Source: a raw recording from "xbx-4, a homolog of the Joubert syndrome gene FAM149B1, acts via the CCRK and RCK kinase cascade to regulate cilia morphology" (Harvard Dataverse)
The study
The authors study XBX-4, the worm homolog of the Joubert syndrome protein FAM149B1, in the cilia of sensory neurons. The collection holds GFP time-lapses of wild type and dyf-18 mutants (DYF-18 is the worm CCRK kinase) in AWA, amphid and phasmid cilia, made for kymographs and particle velocities. All deposited recordings are included, also those filed as not moving or discarded.

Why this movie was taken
It is one of several dyf-18 mutant recordings of the AWA olfactory neuron's cilia, in the head of a live worm. Grey is XBX-4::GFP, expressed from a gpa-4-derived AWA promoter (inferred from the file name); dendrites and tissue autofluorescence may also show. One panel, one focal plane, 488 nm; 214 frames, 0.301 s apart, 0 to 64.1 s; 512 x 512 px, 0.133 µm per pixel. No stimulus is recorded; age, immobilisation and orientation are unknown. Contrast is fixed, with gamma 0.52 and light smoothing; bright spots may clip, and bleaching is uncorrected. The stack was probably motion-aligned, so shifting black edges and whole-image jumps or rotations can be artefacts. Out-of-plane parts are not captured.

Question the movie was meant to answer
Where is XBX-4::GFP in AWA cilia of a dyf-18 mutant, and does any of it move along them, in which direction and how fast?

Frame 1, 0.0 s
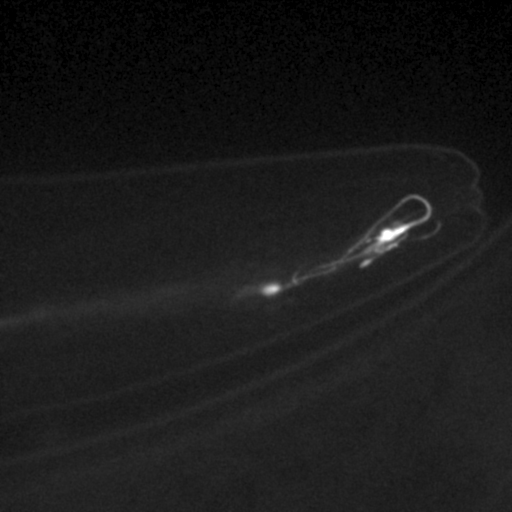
AWA is an olfactory neuron of the amphid that detects odorants such as diacetyl. Its dendrite runs toward the nose and ends in a cilium, which normally fans into fine branches enclosed by the sheath glial cell. From other work, cilia are built and supplied by intraflagellar transport (IFT): kinesin-2 motors carry trains outward from the base and dynein returns them. DYF-18, the CCRK kinase, activates the kinase DYF-5 and so limits ciliary length; losing either elongates cilia (PMC9391949). The recording asks where XBX-4::GFP sits without DYF-18, and whether any of it travels on such trains.

In this mutant XBX-4 enters the ciliary region but is unevenly distributed. It is most concentrated in an elongated mass about 13 µm behind the nose. In a wild-type recording of this reporter, XBX-4 fills the dendrite up to a swelling at a similar distance, where fine branches begin, so the mass is probably the ciliary base. From it one process runs forward, turns back before reaching the nose and returns past the mass to merge with other thin filaments, suggesting an overlong, misrouted cilium. A second short filament curves toward the nose.

A separate bright spot lies farther back, with a faint process continuing behind it near a blurred band that is probably dendrite out of focus. It could be a dendritic accumulation, a displaced base or the end of a backward-growing cilium; continuity is unclear. Movement cannot be judged from one frame.

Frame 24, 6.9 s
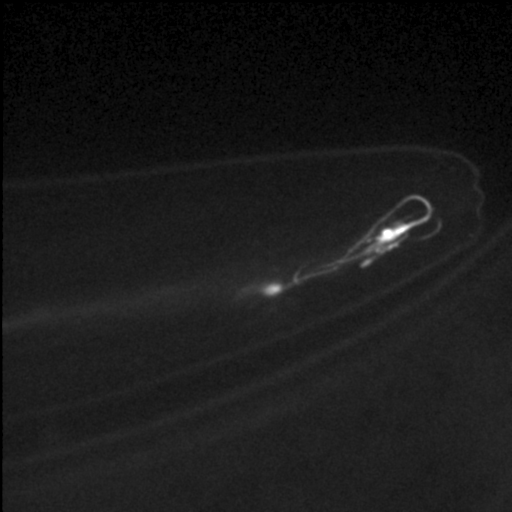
The AWA cilia keep both their shape and their distribution of XBX-4 over these seven seconds. The forward loop still turns back short of the nose, the short filament still curves beside it, and the concentrated mass and the posterior spot stay in place. The misrouted form is therefore an established structure rather than a passing bend, as expected if axonemal microtubules hold it.

XBX-4 labels the loop fairly smoothly, with no distinct particle that can be followed along it. That does not rule out transport. IFT in other worm cilia runs at roughly a micrometre per second, so a train could move a micrometre or more between these views, and closely spaced trains or diffusing protein would look continuous. The large accumulations are probably slowly exchanging or retained pools. The hooked process near the posterior spot looks slightly clearer, but a small focus change could explain that without growth.

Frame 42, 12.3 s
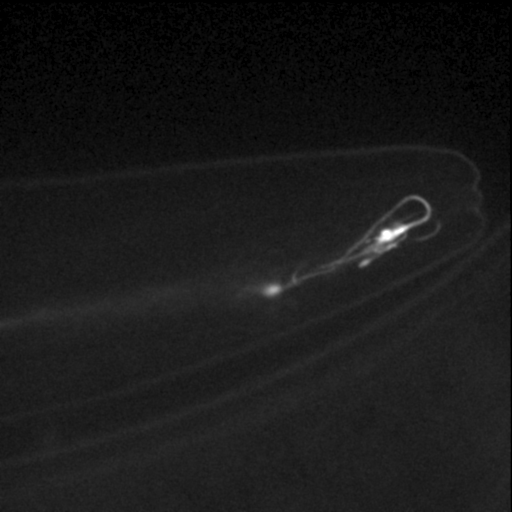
The AWA cilia hold their shape for another five seconds, but the head slips a little through the focal plane. Near 11 s the posterior spot loses about 15% of its signal within about a second, the faint process behind it fades at the same moment, and the outer part of the nearby hook blurs, while the part of the loop leaving the mass becomes slightly brighter. XBX-4 carried between these sites would need many seconds to cross more than 15 µm at typical IFT speeds, so a tilt explains the paired changes better than transport or growth.

XBX-4 remains about three times stronger on the outgoing limb of the loop and around its bend than on the returning part. If the mass is the ciliary base, this lasting gradient could mean less XBX-4 reaches distal regions, but a thicker proximal segment or a return limb lying out of focus would look similar. No discrete packet travels around the loop. In wild-type AWA, movement of the IFT protein OSM-6 is seen in the primary stalk and only very rarely in thin branches (PMC11593760), so a quiet thin process is not by itself a defect; faint or closely spaced trains and diffusing or bound protein all remain possible.

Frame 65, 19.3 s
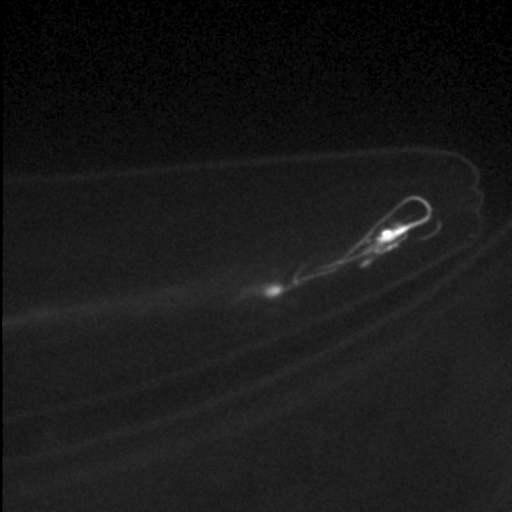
The AWA cilia keep their architecture, and XBX-4 stays concentrated in the same mass, loop and posterior spot. The small differences point to the head tilting or shifting slightly through the focal plane: the hooked process near the posterior spot is visible over a longer stretch again, and the short filament near the nose can be traced a little closer to the loop, while the small accumulation beside the main mass becomes dimmer and softer. Growth or redistribution of XBX-4 would not readily explain these opposite changes, especially as the hook has already faded and returned within seconds.

The recovered hook does suggest a real side branch, or a second process crossing there, so this mutant cilium may keep some branching. XBX-4 still shows no packet that can be followed around the loop. Its steady pattern fits a largely retained or diffusing pool, though weak or frequent IFT-borne movement remains possible.

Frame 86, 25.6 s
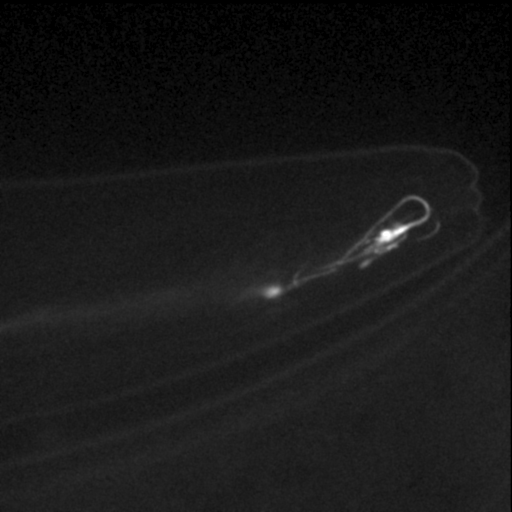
The AWA cilia remain stable, and XBX-4 shows no lasting redistribution over these six seconds. What moves is the tissue: the posterior spot shifts about 0.3 µm relative to the loop by 23 s and then comes roughly halfway back, and the dendrite band and body outline shift slightly with it. Head flexion would do this, so it is not dendritic transport. The hooked process near the spot stays traceable, which strengthens the case for a real branch or crossing process, although one focal plane cannot show whether it joins the long process.

XBX-4 still fills the loop, and no packet crosses it from the large mass around the bend, even at the full frame rate of about three per second, fast enough to follow a train moving a micrometre per second. The lasting pattern shows a stable overall distribution, not immobile molecules: loading, removal and diffusion could be balanced, or trains too dim or crowded to stand out. Worms have a left and a right AWA, so some of the overlapping filaments may belong to the partner neuron rather than to one heavily branched cilium.

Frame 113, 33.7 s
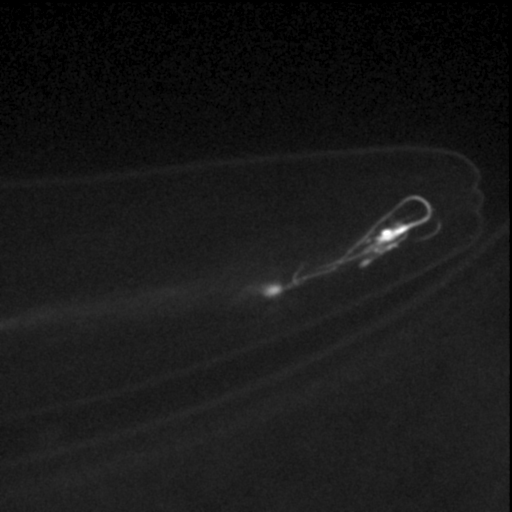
The AWA cilia keep their shape for another eight seconds, and XBX-4 remains concentrated in the large mass and posterior spot, with dimmer signal along the filaments. The hooked process looks a little crisper and its junction-like bend beside the long process is clearer. This fits the earlier reading of a branch or crossing filament drifting in focus, since the nose outline and dendrite band also shift slightly.

Neither the loop nor the short filament near the nose lengthens or retracts measurably, so no fast remodelling is under way. Whole cilia usually change length over minutes to hours, so slow growth or shrinkage caused by losing DYF-18 would not show here.

XBX-4 still forms no packet that can be followed around the bend. The brightest part of the mass may be clipped, which could hide XBX-4 entering or leaving it; its steady appearance therefore cannot distinguish a trapped pool from balanced exchange.

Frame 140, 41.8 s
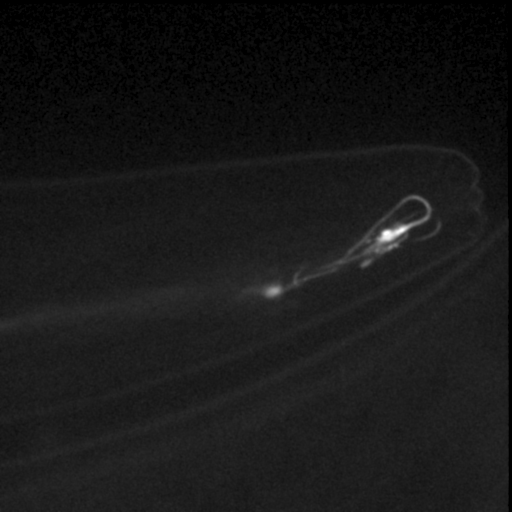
The AWA cilia stay structurally stable for another eight seconds, and XBX-4 keeps its main pools in the mass and posterior spot. The loop, its bend and the short filament near the nose neither extend nor retract.

Behind the posterior spot, the thin XBX-4-labelled process becomes clearer again, brightest near 38 s. It was already present at the start of the recording and had faded since, so it has been refocused rather than grown; the nose outline also changes slightly, as a small tilt would produce. If it joins the spot, the spot is not simply the tip of a backward-growing cilium: it could be a swelling along a longer process, or a dendritic or ciliary-base pool where the dendrite meets the forward-running filament. Continuity remains unproven.

XBX-4 forms no packet that can be followed around the loop or along the long process. Dim or crowded IFT-borne movement remains possible.

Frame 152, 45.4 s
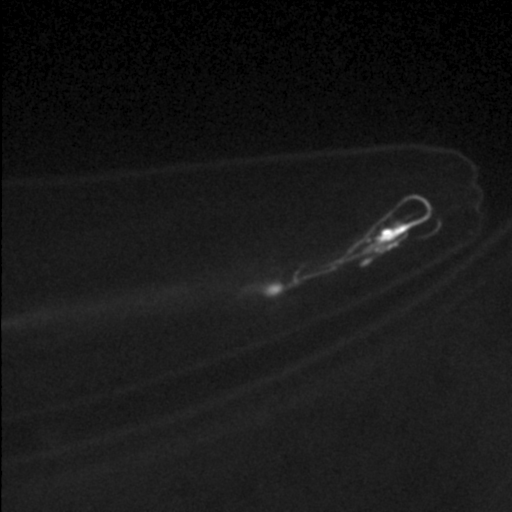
The AWA cilia keep their form and their XBX-4 distribution over these 3.6 seconds. What changes is the surrounding head: the body outline and the posterior spot shift very slightly relative to the loop and large mass, and the lips look a little different. A small head tilt or flexion probably explains this, with image alignment holding the brightest cilia nearly still. The loop keeps its curvature through the shift, as expected if axonemal microtubules and the surrounding tissue support it.

The thin process behind the posterior spot is still detectable but softer, as is the spot itself. Its persistence weakly supports a real process continuing behind the spot, while the softening fits a focus change better than loss of XBX-4. No XBX-4 packet can be followed around the bend, even at closer spacing in time. Isolated bright trains therefore seem unlikely here, but dim or crowded ones could still escape notice.

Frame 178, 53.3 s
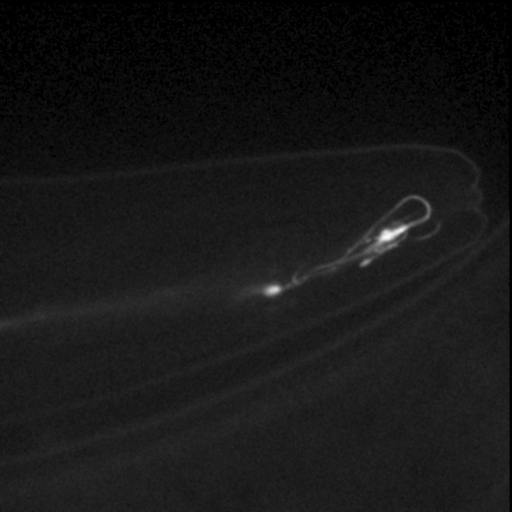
The AWA cilia keep their form, but the head makes one abrupt tilt or roll about two seconds into this interval. Within about a second, near 47 s, the posterior spot brightens by roughly 60% and the small accumulation beside the main mass by a similar amount, while the returning limb of the loop dims by about a third and its bend has been fading as well. The two lobes of the mass blend, the lip outline changes, and most of these differences then persist. A new focal level explains simultaneous gains and losses at distant sites better than XBX-4 traffic: the spot lies roughly 17 µm from the mass, so cargo moving at about a micrometre per second would need well over ten seconds to cross, and no packet is seen crossing.

The hooked process loses about half the signal of its outer part in the same step, leaving mainly the curl at its base. Its shape at any moment therefore depends on focus, and whether it is a side branch or a crossing filament cannot be read from this change. XBX-4 remains continuous around the loop, though dimmer on the distal part, which leaves dim or crowded trains possible.

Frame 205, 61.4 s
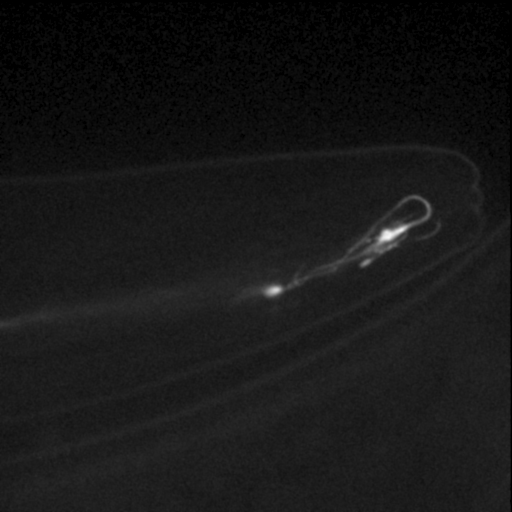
The AWA cilia approach the end of the recording much as they began, with XBX-4 in the same main pools and the loop's bend in place. The head is still drifting slowly through the focal plane: the posterior spot peaks near 55 s and then loses about a tenth of its signal, the small accumulation beside the mass dims until about 58 s and recovers, and the thin process behind the spot brightens over the same seconds. Changes that reverse within seconds and differ between sites fit small movements better than XBX-4 loading or loss. The hooked process is now so faint in its outer part that its apparent opening and closing is not reliable; its base stays in place.

The clearer process behind the spot supports a real continuation there, perhaps dendrite. XBX-4 still shows no trackable packet around the loop. Its stable distribution could reflect bound or diffusing protein, or balanced, dim IFT. It need not mean a failing axoneme: in otherwise normal AWA neurons, cilia stay grossly intact for up to 24 h after IFT is blocked (PMC11593760). From this movie alone, neither the shape nor the apparent lack of movement can be attributed to losing DYF-18.

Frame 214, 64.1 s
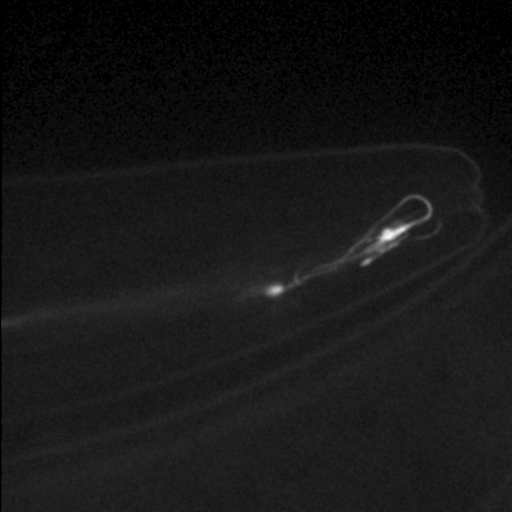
The AWA cilia finish the recording with the same architecture and the same main pools of XBX-4. In these last three seconds the posterior spot loses about 15% of its signal, the process behind it fades and the loop's bend dims slightly, while the small accumulation beside the mass holds. The spot has faded and returned before with head tilts, so another slight shift in focus is likelier than XBX-4 leaving it. Over the whole minute the mass has dimmed by at least a quarter, about as much as the surrounding tissue, which fits bleaching rather than export.

XBX-4 stays smooth around the loop. Across all frames, no packet travels from the mass around the bend in either direction, so isolated trains even a tenth as bright as the filament itself are unlikely, while dimmer or crowded IFT cannot be excluded. The posterior spot's identity also stays open. It lies almost 30 µm behind the nose, farther back than the wild-type swelling where AWA branches begin, which weakly favours a backward-growing ciliary end or dendritic pool over a normally placed base. Overall, XBX-4 enters these cilia and maintains a stable, uneven distribution with no measurable direction or speed.

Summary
AWA detects odorants through a branched cilium near the nose. In worm cilia, kinesin-2 carries IFT trains outward and dynein returns them, and DYF-18 activates DYF-5 to limit ciliary length (PMC9391949). In this dyf-18 mutant, XBX-4 is concentrated in a mass about 13 µm behind the nose, probably the ciliary base because a wild-type recording shows the dendrite ending in a swelling at a similar distance, and in a separate posterior spot, with weaker signal along thin processes. One process loops back short of the nose and returns past the mass.

From 0 to 64.1 s the loop neither grew nor retracted and the pools stayed in place, as expected if axonemal microtubules hold the shape and XBX-4 is retained or exchanges in balance. The mass dimmed by at least a quarter, about as much as the surrounding tissue, which fits bleaching. The main event was an abrupt tilt near 47 s: within about a second the posterior spot brightened by roughly 60%, the loop's return limb dimmed by about a third, the outer part of the hooked process faded and the lobes of the mass blended. Smaller reversible shifts came before and after. Head movement through the focal plane explains these better than remodelling or transport.

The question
The movie answers this partly. Location is clear from 0 to 64.1 s: XBX-4 enters the filaments, is strongest in the mass, and is about three times brighter on the loop's outgoing limb and bend than on its return. Which structure is the base, and whether the posterior spot is ciliary, remain unproven.

No directed movement was found. Followed through all 214 frames along about 15 µm of loop, XBX-4 made no track in either direction; artificial particles a tenth as bright as the filament, moving at 0.8 µm/s, would have shown outside the tilt. Dimmer or crowded IFT could still be missed, so this is not proof of immobility and gives no speed. In another dyf-18 recording, one XBX-4 packet moved away from a similar mass at about 0.5 µm/s during the first 7 s, so losing DYF-18 does not abolish movement. In wild-type AWA, movement of the IFT protein OSM-6 is seen mostly in the primary stalk (PMC11593760), so a thin process may be quiet anyway. Counting packets in many wild-type and mutant cilia is needed before blaming DYF-18.

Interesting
1. The process turns back about 7 µm short of the nose. A cilium too long for its glial pocket, or misguided by it, could do this. The loop is certain; its cause is a guess. Label the sheath glia and axonemal tubulin, and compare wild type and rescued mutants.

2. XBX-4 accumulates about 28 µm behind the nose, with a faint process continuing behind. This could be a backward-growing ciliary end, a displaced base or a dendritic pool. In other organisms, mutating the kinase downstream of CCRK makes IFT proteins pile up in bulged tips (PMC8500422), so a swollen tip is plausible. The accumulation is certain; its identity is open. Image z-stacks with transition-zone and membrane markers.

3. The main mass resolves into two lobes until the tilt near 47 s, with smaller accumulations beside it. These could be a base and a proximal swelling, several branches, or both AWA neurons overlapping. I am moderately sure the mass is composite. Label one AWA mosaically with a transition-zone marker, then bleach one lobe to test whether XBX-4 exchanges.

